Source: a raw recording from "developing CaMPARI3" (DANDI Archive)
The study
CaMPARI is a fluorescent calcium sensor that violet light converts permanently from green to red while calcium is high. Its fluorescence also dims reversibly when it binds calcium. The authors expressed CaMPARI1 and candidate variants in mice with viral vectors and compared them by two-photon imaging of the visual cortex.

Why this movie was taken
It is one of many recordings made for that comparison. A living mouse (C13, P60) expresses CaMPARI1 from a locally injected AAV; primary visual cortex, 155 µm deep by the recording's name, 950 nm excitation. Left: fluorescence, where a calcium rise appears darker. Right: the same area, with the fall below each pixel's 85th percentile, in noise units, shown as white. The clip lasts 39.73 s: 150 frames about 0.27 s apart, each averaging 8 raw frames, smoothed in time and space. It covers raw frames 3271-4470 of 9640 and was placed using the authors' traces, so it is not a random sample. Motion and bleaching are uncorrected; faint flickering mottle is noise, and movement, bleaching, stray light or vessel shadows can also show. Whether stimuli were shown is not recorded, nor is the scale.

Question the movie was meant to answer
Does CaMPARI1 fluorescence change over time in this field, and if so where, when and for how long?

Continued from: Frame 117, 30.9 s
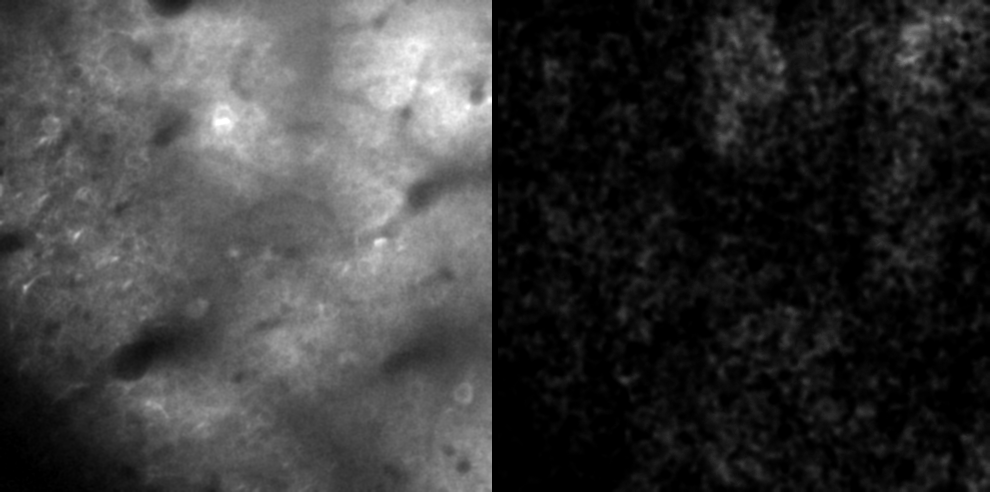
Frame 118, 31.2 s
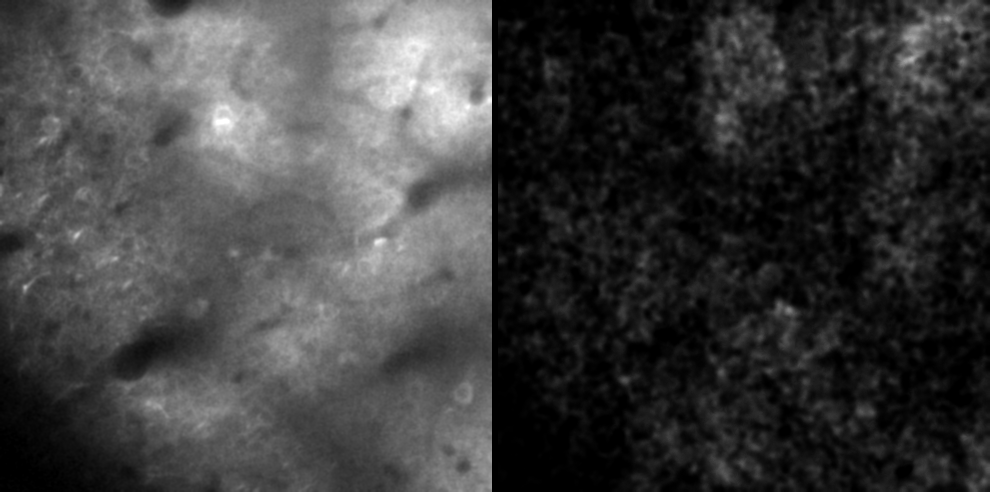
The fourth shared dimming is still growing, and the first sites that might be individual neurons now rise within it. In about 0.3 s the neuropil mottle thickens over most of the field, as continuing synaptic input could cause. Meanwhile a compact signal gathers at the brightly labelled upper soma, which had none of its own at 30.9 s, and a small spot strengthens in the lower central tissue, at the same site that dimmed early in the second episode. If these cells have reached spike threshold, their voltage-gated channels would add calcium on top of the diffuse rise.

The site in the upper part of the brightest patch barely changes and still merges with its surroundings, so it looks less like the start of a cell's transient.

The ring-shaped soma near the lower lateral edge stays sharp in this step, so focus drift does not explain the new growth. One step is too short to confirm firing.

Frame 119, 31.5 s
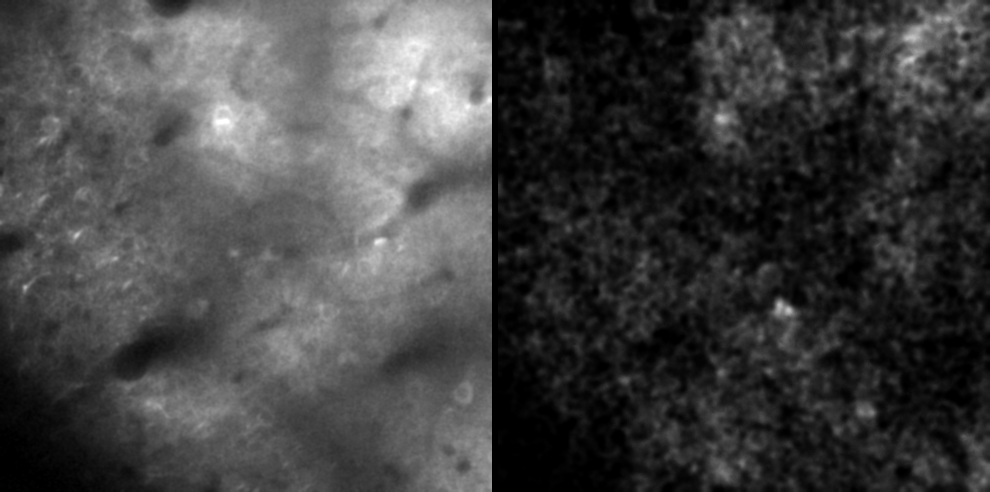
At least two neurons in the lower tissue are probably now gaining calcium faster than the neuropil around them, which makes firing within this fourth episode more likely. The small central spot that appeared at 31.2 s strengthens markedly without moving, and a second, rounder site nearer the lower lateral edge also becomes clearer. The upper soma's signal tightens into a compact spot over the cell. Spikes opening voltage-gated channels would load these somata this way, while the surrounding mottle thickens only slightly.

The central spot is two-lobed rather than round and lies close to a small dark streak, probably a vessel. The streak does not move, and at rest the same place holds a small soma with a dim centre, so sensor dimming on either side of a nucleus explains the two lobes better than displacement. A faint, cell-sized ring just above it may be another cell's cytosolic sensor dimming, but it is barely above the mottle.

The ring-shaped soma near the lower lateral edge looks unchanged over this step, so a field-wide focus shift explains these selective gains poorly. Their separate recoveries would be the stronger evidence.

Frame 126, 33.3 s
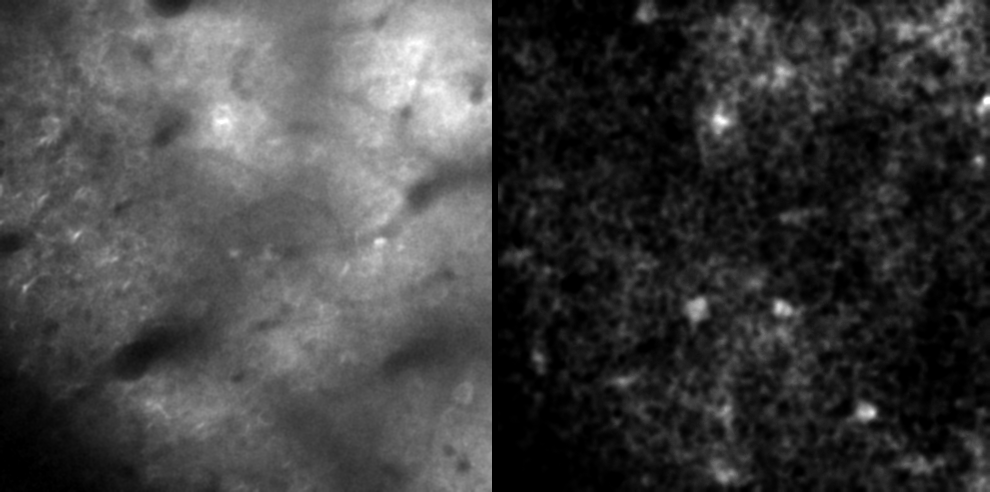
The fourth episode is recruiting neurons one after another. The two-lobed central site peaks around 32.0 to 32.5 s, about 16% below rest, and is weakening by 33.3 s, while the one nearer the lower lateral edge becomes stronger and compact. A third lower-tissue neuron joins, the same lower central cell that was active in the first episode: its faint dimming at 32.5 s becomes a filled, cell-sized signal by 33.3 s, and its labelled soma nearly vanishes into the neuropil, as calcium-bound CaMPARI would. The upper soma intensifies until about 32.5 s and stays dim. Meanwhile the neuropil, deepest at 32.0 s at about 4.5%, is only slowly easing, so spiking probably keeps loading these cells just after shared input has peaked.

More sites respond at the borders of the field. A cell-sized spot beside the dark vessel at the upper edge appears only now and peaks near 32.8 s, and the two lateral-edge sites of the second episode dim again. All lie near vessels, but no displacement or widening accompanies them, so calcium is the likelier cause. The faint ring above the central site disappears by 32.0 s, so it is unlikely to be a responding cell.

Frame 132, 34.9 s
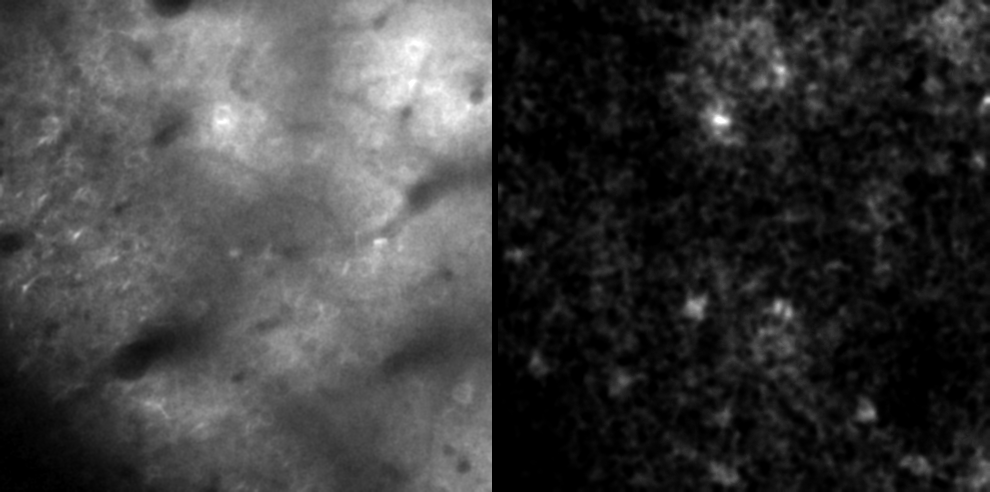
The fourth episode is easing: shared neuropil calcium is probably falling first, and the lower-tissue neurons follow. The neuropil recovers only from about 4% to 3% below rest, while the three compact lower signals stay strong until about 33.9 to 34.1 s and then decline on different schedules. The cell nearer the lower lateral edge falls fastest and the third neuron fades after it, whereas the two-lobed site changes little until about 34.7 s. Unequal spiking, calcium loads or clearance could explain these tails, and slow release from CaMPARI would stretch them all.

The brightly labelled upper soma instead strengthens to about 34.4 s and remains dimmed at 34.9 s, so calcium entry probably continued there as shared input waned. Its outline and that of the lower lateral ring are no sharper than before, so this late dimming is not simply its sensor-poor nucleus coming into focus.

Diffuse dimming lingers in neuropil beneath the two-lobed site and above the upper soma. Such patches could be processes of the active cells or local groups of inputs that stay active longer than the rest.

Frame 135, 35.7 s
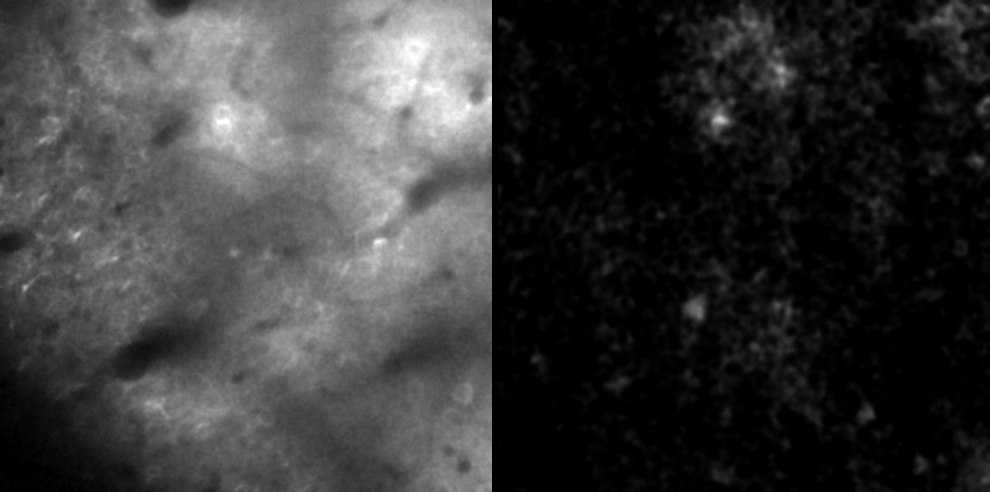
Calcium is probably falling toward rest across the cortex, with a few somata lagging slightly behind the neuropil. Mottle thins with each step from 34.9 to 35.7 s and almost vanishes from the central and lower tissue, and the neuropil passes half recovery near 35.5 s. The brightly labelled upper soma now declines as well, steadily losing the dimming it had held at 34.9 s, so calcium removal there has probably overtaken entry.

Among the lower neurons, the two-lobed site breaks into faint fragments and the cell nearer the lower lateral edge leaves only a weak trace. A compact cell medial to the two-lobed site stays clearest and shrinks little. A larger load, a few late spikes or slow release from CaMPARI could explain this holdout; a change common to the whole field could not.

The ring-shaped soma near the lower lateral edge does not change in contrast as the field brightens, so the clearing is not a return of focus. Neuropil dimming persists above the upper soma and in the upper lateral corner, as between earlier episodes, so a slow local change probably lies beneath the faster transients there.

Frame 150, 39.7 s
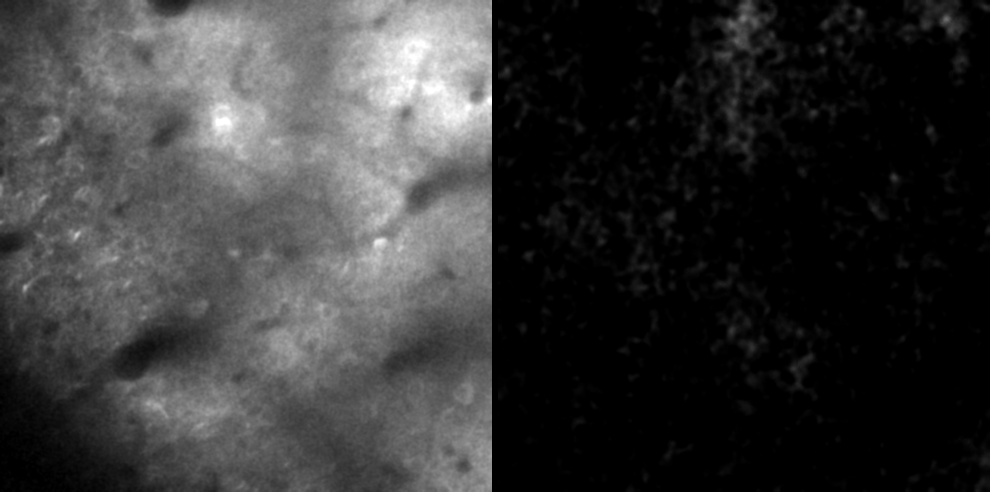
The last active neurons return to resting calcium, and the clip ends in a weak, diffuse dimming without clear firing. The upper soma and the compact lower cell shrink by 36.3 s and are gone by about 37.1 s, when the neuropil as a whole is back to its resting brightness. The lower cell's round body is visible again, as expected when CaMPARI1 releases calcium and brightens.

From 37.9 to 38.9 s mottle returns in patches of neuropil, about 1.5% below rest, then partly thins by 39.7 s. Weak synaptic input could cause this, and the somata show no change in outline that would point to focus drift. Dimming above the upper soma and in the upper lateral corner has not fully cleared since about 25 s. Field-wide bleaching cannot explain it, because the rest of the tissue regained its earlier brightness; sustained weak activity or a slow local change could.

Across the clip, the staggered somatic transients lasting seconds are the strongest evidence of activity. The broad neuropil dimmings come without visible movement, so shared calcium is their likeliest cause, although a blood-volume change is not excluded.

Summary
Neurons in visual cortex, probably layer 2/3, make CaMPARI1. Spikes admit calcium through voltage-gated channels; the calcium-bound sensor dims, then brightens as pumps and exchangers clear the calcium.

The cortex began near rest, apart from one small transient in the brightest patch at 2.4-5 s. A broad neuropil dimming then deepened steeply near 7 s, reached about 3.4% at 8.3 s, and several somata dimmed more strongly within it. The upper soma was deepest from about 9 to 12 s, while a late cell in the brightest patch rose at 12.0-12.8 s as a neighbour recovered. Most tissue was quiet from about 15 to 18 s.

A second episode began near 19 s. A different cell in the brightest patch led it and was recovering before the upper soma peaked near 21.6 s and again near 24.5 s. A third, at 28.0-29.9 s, recruited no clear neuron. A fourth, from 30.4 s, reached about 4.5% in neuropil and recruited the upper soma, lower-tissue neurons and cells at the field's edges in sequence; the last recovered by 37.1 s. Weak, diffuse dimming followed. The tissue neither slid nor visibly blurred during these episodes.

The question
Yes: fluorescence clearly changes, and calcium is the likeliest cause at about twenty compact sites. The best evidence is the upper soma (about 8-14, 20-26 and 31-37 s), three separate cells in the brightest patch (about 8-15, 12-15 and 19-23 s) and the lower-tissue neurons (the lower central cell at about 8-14 s, and three cells at about 31-36 s). The unclipped ones dim by 10-18% for roughly 2.5-6 s at half depth, in line with visually evoked CaMPARI1 responses near 10% in other V1 recordings [PMC9871923]. The 12.8 s frame shows separate compact signals, and the 25.3 s frame shows the upper soma dimmed while most neuropil is quiet.

The neuropil also dims by 2.5-4.5% in four broad episodes. Shared calcium fits best, because sideways movement stays below a tenth of a pixel, fine detail keeps its contrast and vessels keep their width; blood volume or a very small depth shift is not excluded. The crescent beside the lateral vessel is least reliable, since its dimming is paired with slight brightening, as local displacement gives. The movie cannot give spike timing, and no stimulus record shows what drove the cells.

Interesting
A core repeats while other cells change. Of 21 compact sites, six, including the upper soma, respond in the first, second and fourth episodes, while ten clearly respond in only one. Shared input may reach a stable core plus a shifting set. Moderate confidence; longer recordings with logged, repeated stimuli would test whether each set follows a particular stimulus.

The broad dimmings may follow a clock. The three large episodes reach half depth at 7.2, 19.5 and 30.9 s, about 12 s apart. Counted from the start of each recording, the same 12 s cycle, at a similar phase, fits the mean brightness of five other recordings in this dataset, from four mice in all. Related work with this sensor showed gratings for 4 s followed by up to 8 s of grey [PMC9871923], so a timed visual stimulus is a plausible driver. The third episode falls off the cycle and may be spontaneous. Moderate confidence; the stimulus log would settle it.

Neuropil leads, then both recover nearly together. In the first and fourth episodes neuropil reaches half depth before most clear somata, by up to about a second. Somata stay deep while it slowly eases, but half recovery differs by only about a second in most cells. Synaptic input that precedes spiking could explain the lead, and slow calcium release from CaMPARI could blur the tails. Moderate confidence in the order, low in its cause; recording spikes electrically from a labelled cell during imaging would separate them.

